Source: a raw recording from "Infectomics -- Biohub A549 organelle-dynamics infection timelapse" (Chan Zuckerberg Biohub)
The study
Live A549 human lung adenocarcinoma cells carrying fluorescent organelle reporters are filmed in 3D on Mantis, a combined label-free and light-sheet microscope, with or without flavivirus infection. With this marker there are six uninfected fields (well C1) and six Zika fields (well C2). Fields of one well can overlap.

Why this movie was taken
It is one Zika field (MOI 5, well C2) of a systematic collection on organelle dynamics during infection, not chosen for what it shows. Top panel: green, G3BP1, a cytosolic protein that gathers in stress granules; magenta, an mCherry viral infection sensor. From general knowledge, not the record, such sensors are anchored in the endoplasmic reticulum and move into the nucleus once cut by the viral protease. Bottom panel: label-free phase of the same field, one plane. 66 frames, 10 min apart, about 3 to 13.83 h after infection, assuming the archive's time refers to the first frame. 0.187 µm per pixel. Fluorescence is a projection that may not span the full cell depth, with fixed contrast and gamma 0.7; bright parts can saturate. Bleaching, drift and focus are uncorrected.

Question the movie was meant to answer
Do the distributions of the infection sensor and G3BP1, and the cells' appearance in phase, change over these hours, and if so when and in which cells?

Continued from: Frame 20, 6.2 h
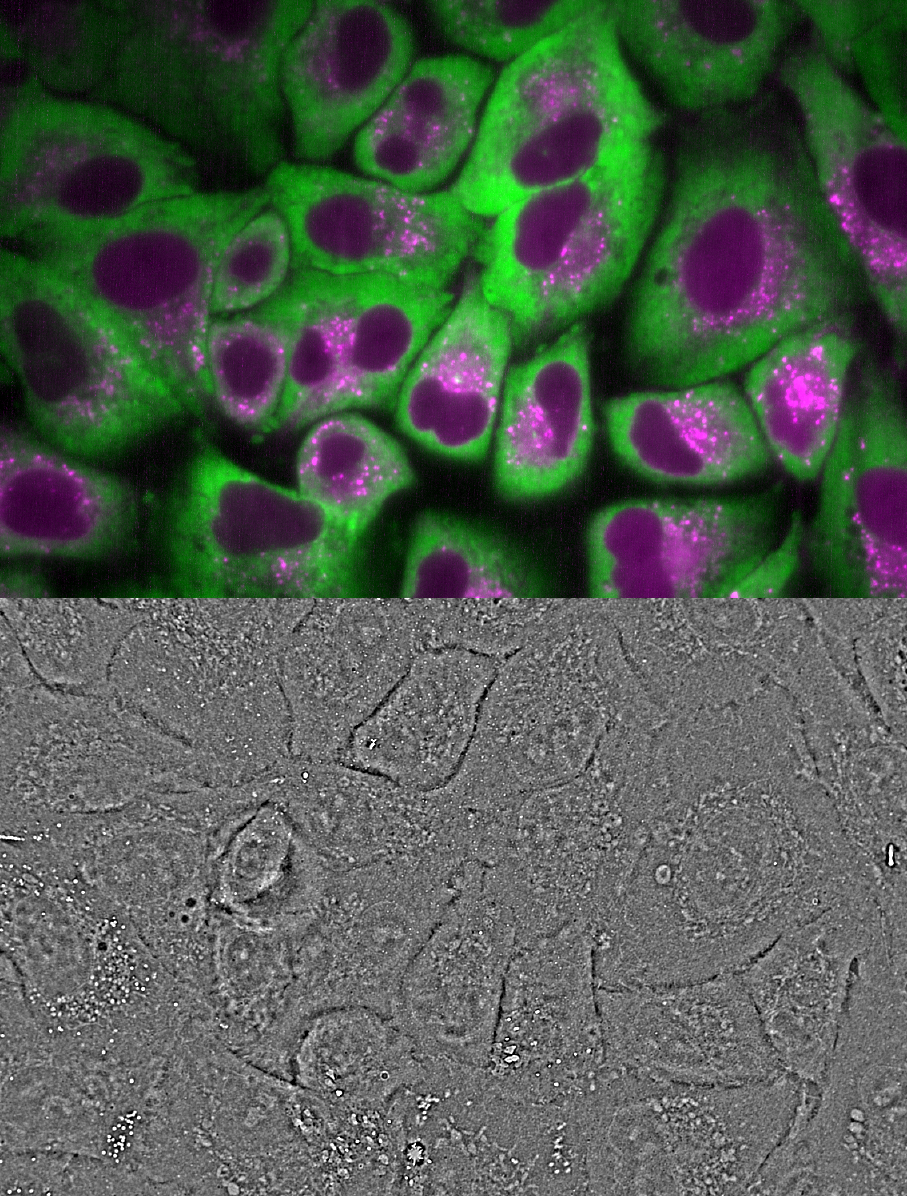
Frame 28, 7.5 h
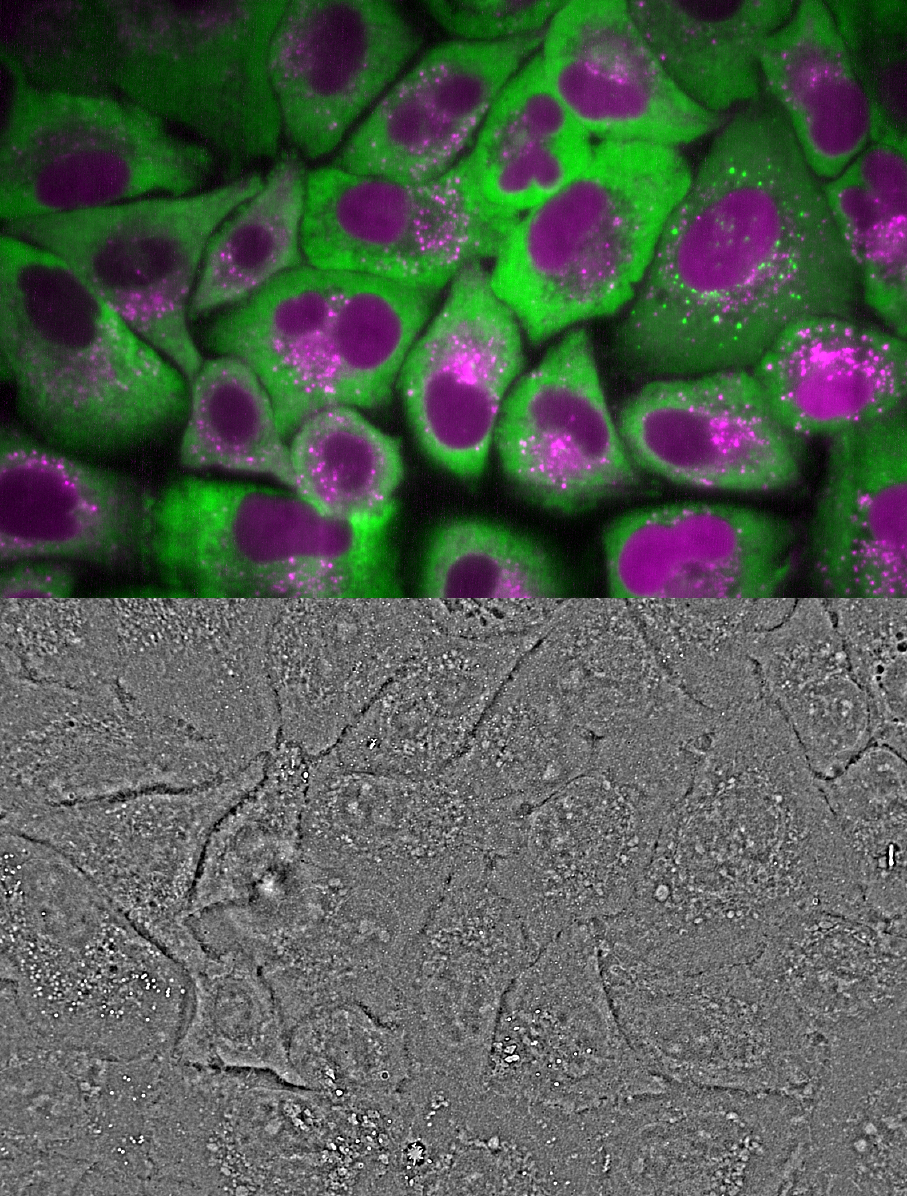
The large vacuole-bearing cell is the first here to mount a stress-granule response. Its G3BP1 is still diffuse at 6.7 h, condenses into many cytoplasmic granules by 6.8 h and stays punctate through 7.5 h. The abrupt onset suggests that stalled translation released mRNA to nucleate G3BP1 assembly, perhaps through PKR sensing viral double-stranded RNA and phosphorylating eIF2α. Its nuclear sensor has more than doubled since 5.5 h, so sensor entry preceded granules by about an hour. Neighbours lack comparable granules, which argues against a field-wide stress such as light damage.

In the cell that had a brightening lobed nucleus, sensor now fills the nucleus at about twice its 6.2 h level while the perinuclear haze fades, supporting cleavage. Its G3BP1 stays diffuse, so nuclear sensor entry need not bring granules. The bright-puncta daughter's nucleus also fills, while the elongated central cell's only starts to rise from about 7.2 h.

Division continues. One of the paired G3BP1-bright cells rounds up by 6.8 h, and its two daughters have re-formed nuclei by 7.3 h, one strongly lobed by 7.5 h. A right-edge cell also pales by 6.8 h and is two daughters by 7.0 h.

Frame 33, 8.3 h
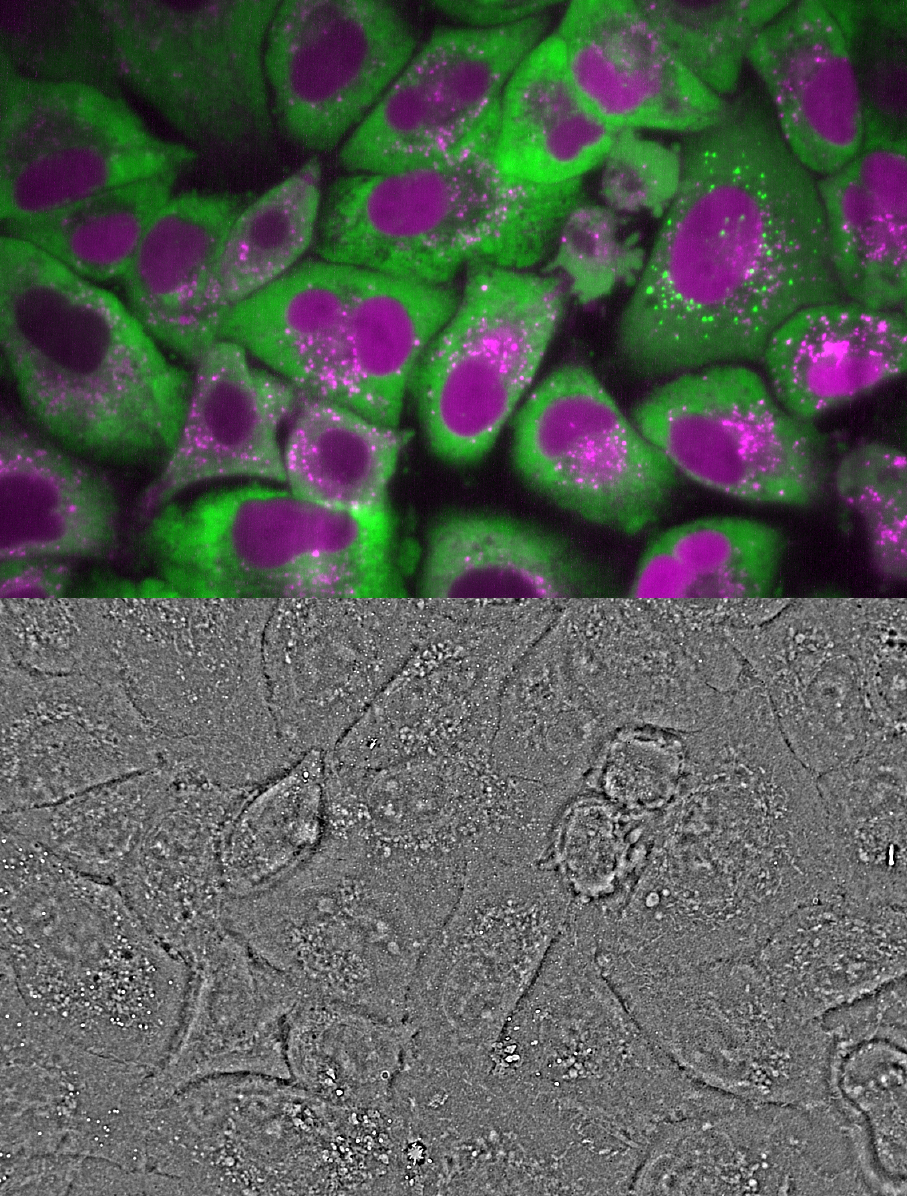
Sensor is moving into nuclei in more cells, consistent with spreading NS2B-NS3 activity, and the cell cycle continues alongside it. In the elongated central cell, nuclear sensor rises steadily, to about 1.5 times its 7.5 h level, while its dense perinuclear haze thins into puncta. Its paired-nucleus neighbour and, later, the tapered cell beside it brighten too. A brightening of the whole field at 8.3 h also occurs in uninfected wells and is not biological. The nuclei of the two small adjacent cells and the large cell rich in refractile granules stay flat through it, so infection or sensor cleavage is not synchronous.

The vacuole-bearing cell keeps its stress granules, which become fewer, brighter and somewhat larger, perhaps through fusion; no other cell clearly joins it.

The G3BP1-bright cell next to it, whose nucleus already held substantial sensor, loses its nuclear border by 8.0 h, forms a metaphase plate by 8.2 h and becomes two blebbing bodies by 8.3 h. The plate favours cytokinesis over apoptosis. Another cell rounds at 7.7 h and divides by 7.8 h. Its nucleus had been gaining sensor before its border failed, and its daughters' nuclei hold about the same or slightly more, so cleavage does not stop division.

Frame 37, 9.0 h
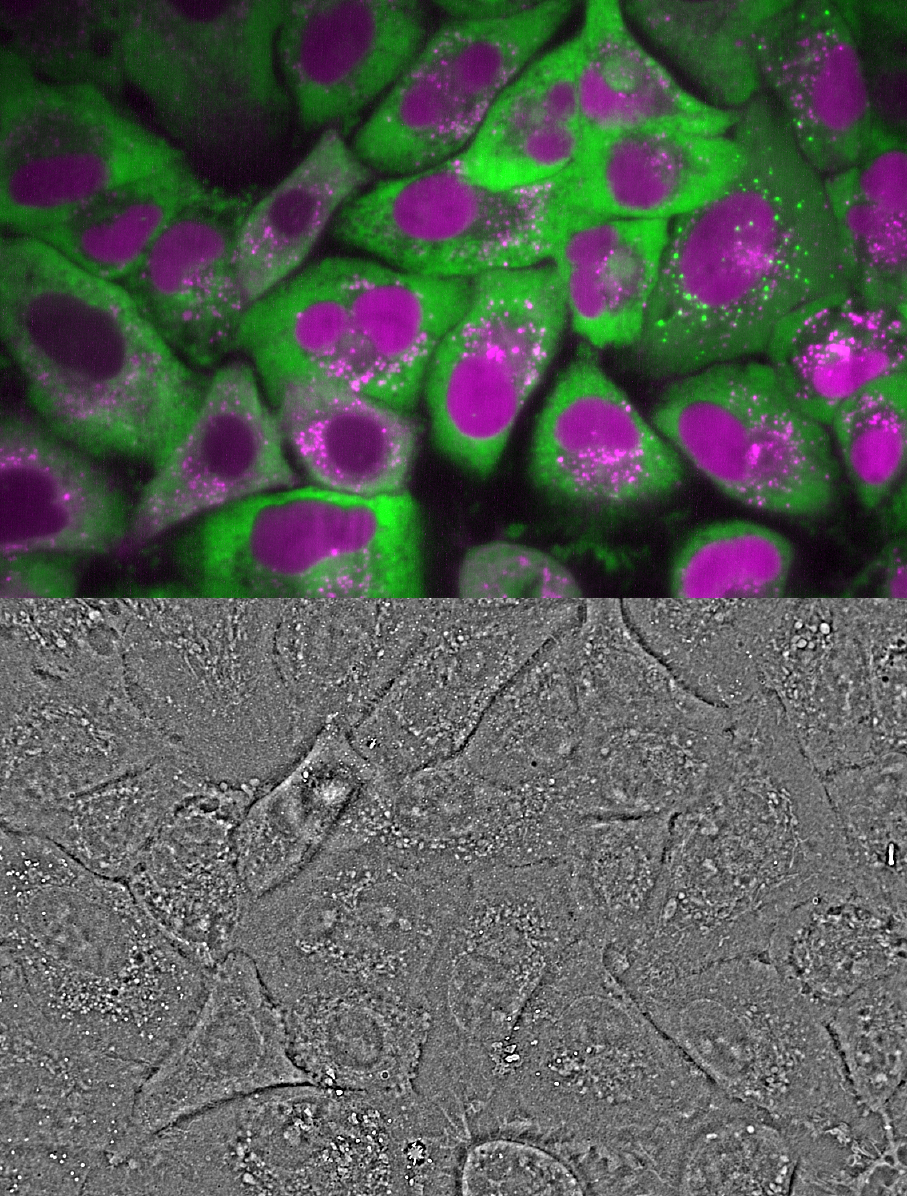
Vacuolation appears to begin in sensor-positive cells. In the bright-puncta daughter near the right edge, small G3BP1-free spaces open among the sensor puncta at 8.8–9.0 h, and by 9.0 h phase shows a first clear crescent beside the nucleus of one of the left sensor-positive pair. Such spaces may be swelling ER, though they are still small.

The dividing cell completes cytokinesis, and its daughters quickly rebuild nuclei that take up sensor. By 8.5 h the two blebbing bodies are smooth, spreading cells. Nuclear sensor strengthens by 9.0 h, and one nucleus becomes strongly lobed around a faint, round G3BP1-rich patch visible from about 8.7 h. Such rapid recovery probably reflects import of sensor already cut in the mother. Neither daughter forms stress granules.

The vacuole-bearing cell keeps a few bright granules, with no clear change in how they are spread. A neighbouring sensor-positive cell shows several G3BP1 specks at 9.0 h, a possible second responder needing confirmation.

A sensor-low cell beside the gap rounds up with retraction fibres and loses its nuclear border between 8.8 and 9.0 h, probably entering mitosis. The two small adjacent cells and the large granule-rich cell keep dark nuclei.

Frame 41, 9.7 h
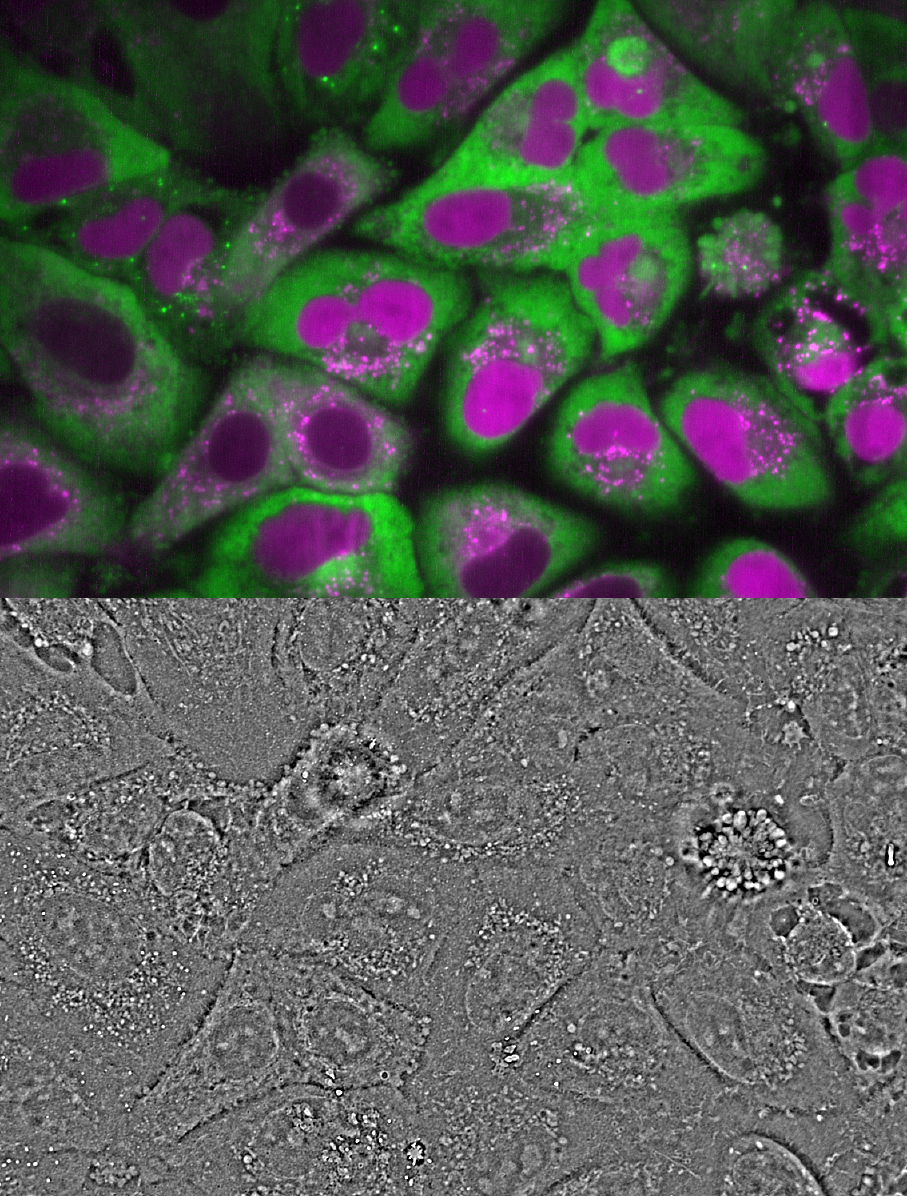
Vacuolation becomes plain while the first granule-forming cell dies. The bright-puncta cell near the right edge opens pockets by 9.2 h that join into a near-complete moat by 9.7 h. In one of the left sensor-positive pair, a thin-walled crescent nearly encircles the nucleus in phase by 9.2 h, matched by G3BP1-free space. Both cells of the pair then form G3BP1 granules by 9.5 h, so vacuolation and stalled translation can occur in the same cell.

The large granule-bearing cell is still flat with an intact nucleus at 9.3 h, a detached, heavily blebbing body by 9.5 h and more compact by 9.7 h. Nuclear sensor disperses and most granules vanish. It showed no new vacuoles beforehand, and without a metaphase plate or daughters, apoptosis fits better than mitosis.

The sensor-positive cell below it forms many G3BP1 granules at 9.2 h and loses them by 9.5 h, so stalled translation may have recovered. The suspected second responder's granules are clear at 9.2 h, then thin out.

The rounded sensor-low cell divides by 9.2 h. Its visible daughter nucleus stays dark, so mitotic mixing alone need not fill nuclei. Round G3BP1-rich patches sharpen beside indented nuclei in several sensor-positive cells, perhaps at viral replication zones.

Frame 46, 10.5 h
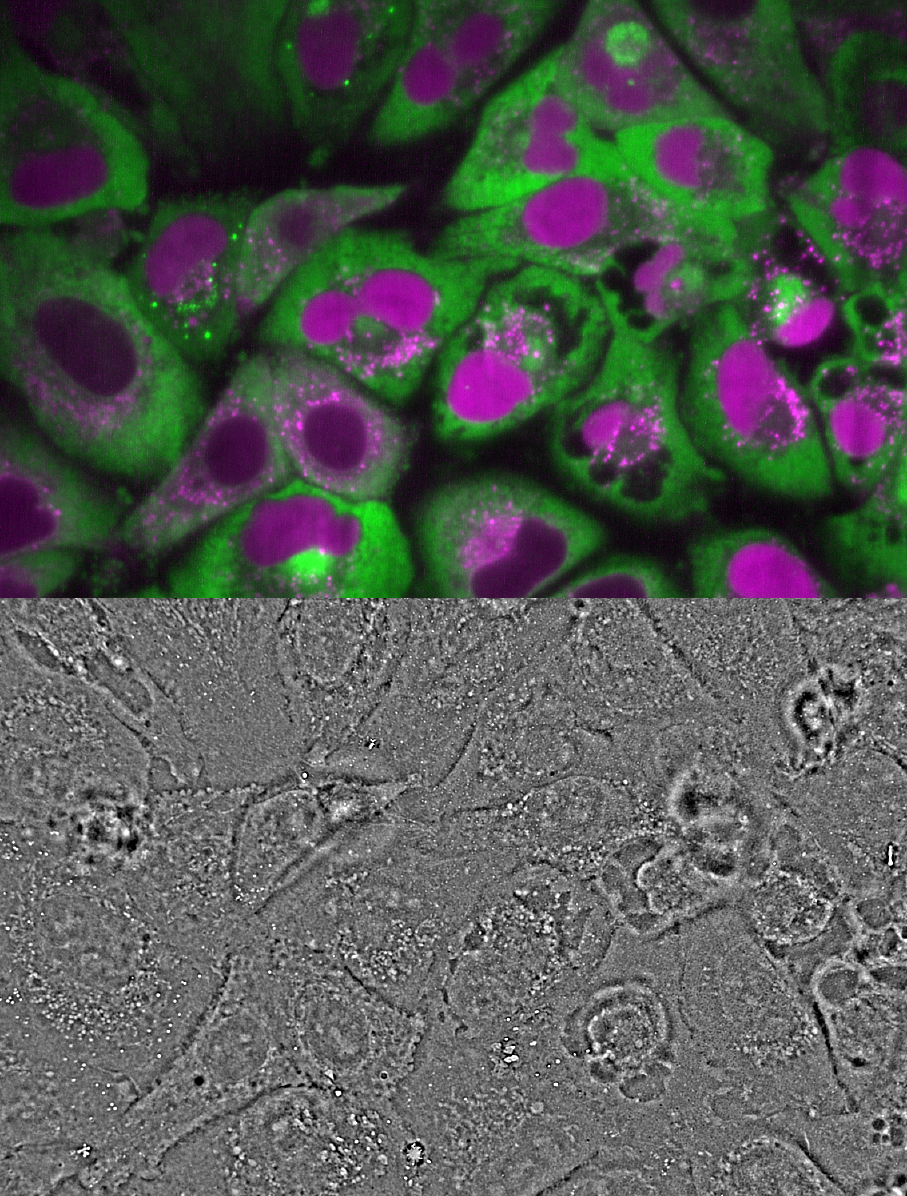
Vacuolation now spreads through the sensor-positive cells, one after another. The lobed-nucleus cell beside the dying body opens small G3BP1-free spaces at 9.8 h, and by 10.2 h they nearly encircle its nucleus. The cell below it follows from 10.2 h and the neighbouring oval cell from 10.3 h. Matching rounded outlines in phase support real compartments. They form around the nucleus and its indented G3BP1-rich zone, so they are probably swollen ER, as in the paraptosis-like death described for Zika (PMC6971992). In the left pair the earlier crescent has closed by about 10.2 h, so vacuoles can be transient. The two sensor-dark cells stay intact, but so do several sensor-bright ones, so cleavage precedes vacuolation without fixing its timing.

Two more sensor-positive cells collapse. The suspected second responder near the right edge blebs at 9.8 h and is gone from the imaged layer by 10.0 h, without obvious vacuoles. One of the left granule-bearing pair, with clear spaces beside its nucleus, is a refractile body by 10.5 h. Neither shows a metaphase plate, so death is likely, although the second could still be mitotic. Its neighbour keeps its G3BP1 granules, whereas the newly vacuolating cells form none clearly, so vacuolation need not bring stress granules.

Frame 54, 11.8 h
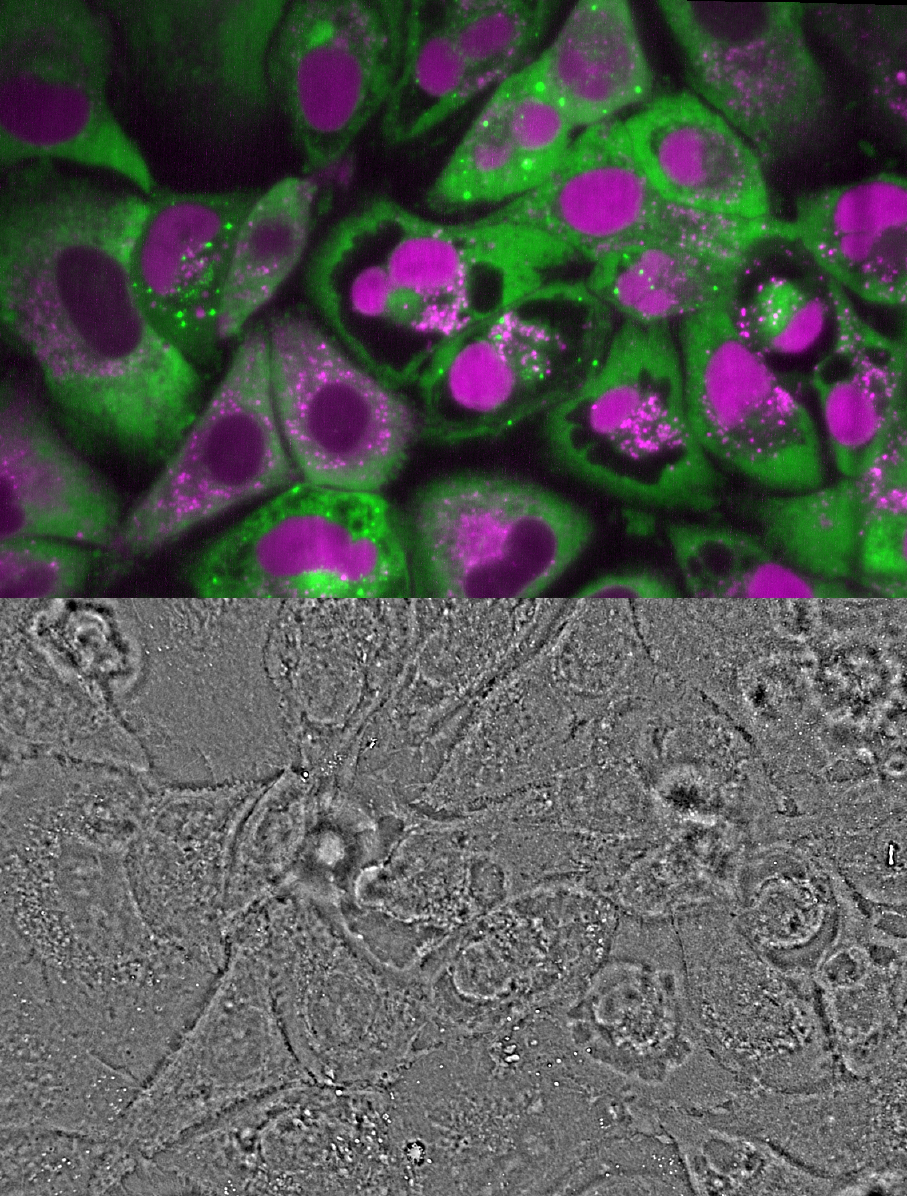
Vacuolation recruits new cells and the existing compartments join up, probably because swollen ER membranes fuse. The paired-nucleus cell opens small G3BP1-free spaces by 11.0 h, and these nearly surround its nuclei by 11.8 h. In the oval cell the scattered spaces become one large crescent by 11.0 h, pressing G3BP1 into a thin rim. The G3BP1-bright cell below turns holed and patchy from 11.3 h. The lobed-nucleus cell does the opposite: its spaces are gone by 10.7 h and it persists as a smaller cell, so vacuoles can collapse or empty without immediate lysis.

G3BP1 granules now appear in both the oval and lobed-nucleus cells, so stalled translation may accompany or follow ER damage. In an upper cell, small spaces open at 10.7 h and bright granules at 10.8 h. Its neighbour's round G3BP1-rich patch persists to 11.3 h and vanishes by 11.5 h, leaving only a few small granules; the patch may have dispersed into the cytoplasm.

The two small sensor-dark cells stay unvacuolated, still linking vacuolation to infection. The left pair's refractile body leaves without visible daughters, favouring death over mitosis.

